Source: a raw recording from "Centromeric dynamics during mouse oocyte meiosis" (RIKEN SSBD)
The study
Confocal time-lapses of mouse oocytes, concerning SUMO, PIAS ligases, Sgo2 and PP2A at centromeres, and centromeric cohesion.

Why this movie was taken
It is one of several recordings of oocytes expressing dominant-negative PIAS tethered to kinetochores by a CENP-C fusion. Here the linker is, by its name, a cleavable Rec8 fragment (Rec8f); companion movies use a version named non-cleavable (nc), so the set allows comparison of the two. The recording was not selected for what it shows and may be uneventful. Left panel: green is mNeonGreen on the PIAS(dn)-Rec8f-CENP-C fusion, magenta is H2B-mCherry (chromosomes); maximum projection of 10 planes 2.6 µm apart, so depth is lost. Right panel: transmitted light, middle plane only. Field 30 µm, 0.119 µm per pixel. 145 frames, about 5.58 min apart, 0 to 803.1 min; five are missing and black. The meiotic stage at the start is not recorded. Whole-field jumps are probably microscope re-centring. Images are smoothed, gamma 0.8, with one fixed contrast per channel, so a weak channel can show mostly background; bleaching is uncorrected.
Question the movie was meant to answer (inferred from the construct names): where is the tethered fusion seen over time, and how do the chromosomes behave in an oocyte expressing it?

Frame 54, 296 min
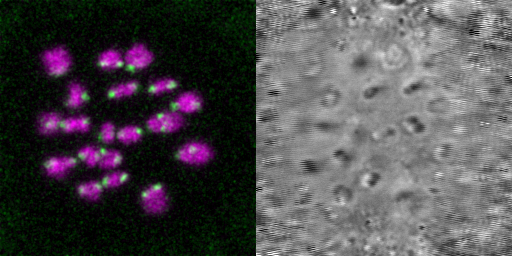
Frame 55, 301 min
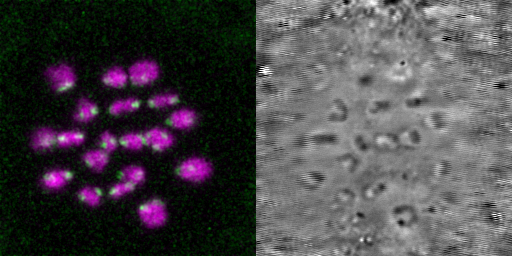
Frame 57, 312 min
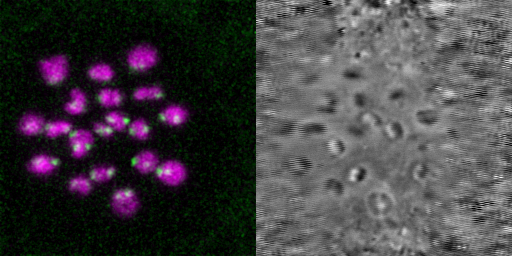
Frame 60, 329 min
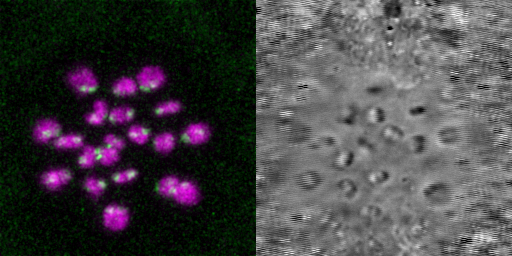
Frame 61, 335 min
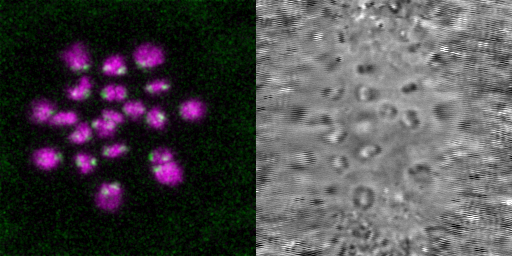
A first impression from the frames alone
Unaligned bivalents seem to lie in a thin sheet near the image plane, not in a ball. Frames: from about 296 to 502 min, many bivalents are visible together in the single middle transmitted-light plane, and close to 20 are spaced in projection with little overlap over an array nearly 20 µm across. A spherical or barrel-shaped array should put many bodies out of focus and overlap more. Established: a mouse prometaphase belt or metaphase plate is flat and is seen as a disc when viewed along the spindle axis. Inference: part of the apparent 'no plate' interval could be a disc seen face-on, but the inner rods lie within that plane with opposed foci, which a simple face-on plate would not give. The alternatives are a flattened spindle with chromosomes spread along its axis, or a belt whose inner bivalents were pulled sideways. The notes treat this mainly as failed congression and do not use the depth information in the transmitted light.

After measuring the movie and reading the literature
Scattered chromosomes may be a plate seen face-on
For about an hour and a half, and probably longer, the chromosome pairs of this mouse egg cell lie in a thin layer facing the camera, probably the usual belt or plate seen nearly end-on, so their scattered look in this movie does not show that they failed to line up.

The first reader suspected that this oocyte's apparently unaligned bivalents lie in a thin sheet. At f54-69 (about 296-385 min) that holds. Eighteen or more of 20 bodies are separable in 16 of 16 frames; simulated slabs about 3 um deep passed through the same segmentation give 59 of 60, balls 8 of 60 and shells 20 of 60 (39). In transmitted light 83-84% of chromosome positions show structure, central bodies included (17). For f71-91 the support is weaker: the count still holds (16 of 19), but transmitted light is no better than at earlier stages of the same movie (17,39). An earlier close-pair argument failed its control and is withdrawn (39). Maximum projection discards depth and merges overlapping bodies; it would hide bodies rather than separate them, but over-splitting can raise counts, and the thickness is an estimate.

What is the sheet? Mouse chromosomes first gather as a belt around the future equator, then stretch into a plate (27). Here a ring with inward-facing foci precedes the disc (1), and at f92-104 the disc narrows from 16.6 to 8-9 um while its length stays 17-19 um (22), with fibres then crossing it (2). In sister oocyte L26 an edge-on plate opens to a disc and closes again (22,23). A belt or plate viewed nearly along the spindle axis is therefore the best reading, at about 70%. The poles are unlabelled, so this is inference.

One test went against the simplest version. Rods in a tilted circular disc should follow its short axis; they do so in 2 of 19 frames here and 0 of 19 in mut_L23 (40). In favour, rods turn independently of the array in both oocytes (32,40), which an axis fixed in the sheet would not predict. In mut_L23 the first-separating sets still form one round array, then appear as two round, offset sets, the offset lying near the earlier rod direction (15,41): an oblique spindle whose array shape was a poor guide to tilt. That is one oocyte. Slanted or rearranging bivalents remain possible; inner bivalents are indeed more stretched than outer ones here (31), as already reported for inner bivalents (27,33).

The pattern is sustained in 1 of 5 other movies and brief in 2 of 5, the brief ones failing both sheet tests (17,39). It does not bear on linker cleavage. The source text was not available (8,19,25,38). The use of this finding is a caution: the view alone does not establish failed congression. The original z-stacks would settle it.

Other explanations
1. Flattened spindle whose axis lies in the sheet, chromosomes spread along it (about 15%). For: parallel inner rods; rods nearer the long than the short axis in 13/19 and 16/19 frames (40). Against: rods turn independently of the array (2/2 oocytes; 32,40); preceding ring (1); later plate and fibres are across the short axis (2); face-on separating sets in mut_L23 (41).
2. Belt with inner bivalents stretched or drawn sideways, incompletely aligned (about 10% alone, probably a contributor). For: inner/outer differences (31) and the failed short-axis test (40).
3. Ball or filled volume (about 5% for f54-69). Against: 18 or more bodies in 16/16 frames against 8/60 in simulated balls (39). Less firmly excluded for f71-91, where only the count (16/19) speaks.
4. Deep transmitted-light focus. It can explain much of the TL result, and TL showed no clean tilt signature (36); it cannot explain the body count.
5. Compression of the oocyte: no evidence; sister oocytes show edge-on plates in the same kind of recording (10-14).

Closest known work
PMC12457643 (opened; 27,33,37), nearest: Kif11-haploinsufficient mouse oocytes. Same: chromosomes go to the rim of the future equator (prometaphase belt, citing Kitajima 2011); inner ones stretch earlier than outer ones (citing Takenouchi 2024); its Fig. 4 caption suggests equator maps with stretched inner and unstretched outer pairs in the heterozygote. Differs: 3D data, labelled spindles, Kif11 dose, no PIAS fusion. Left as new: only the caution that a face-on sheet in these projections can be mistaken for failed alignment, and the unexplained rod direction.
PMC7253481 (opened, but the search terms gave no match; 30): Prc1 and spindle bipolarization, related by topic.
PMC3816256 (not opened, abstract only; 35): Sgol2 promotes congression and biorientation of bivalents and limits stretching.
Kitajima 2011 and Takenouchi 2024 seen only as citations.

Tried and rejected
Close-pair statistic from point simulations (18): withdrawn after the rendered control (39). TL visibility as a general sheet detector: fails for f71-91 and for the L26 and L21 discs (17). TL visibility along the two axes: weak (36). Affine tracking as proof of rigid tilt: residuals 0.45-0.8 um, little better than 2D rigid in most steps (22). Rod direction against disc short axis, with mask axes (39) and centroid axes (40): against simple tilt both times; sister discs L26 and L21 gave only one usable frame each, so there is no positive control. Outer bodies larger: main only, not mut_L23, L26 or L21 (31). First simulation run gave no output (16). 3D structure-from-motion not attempted.

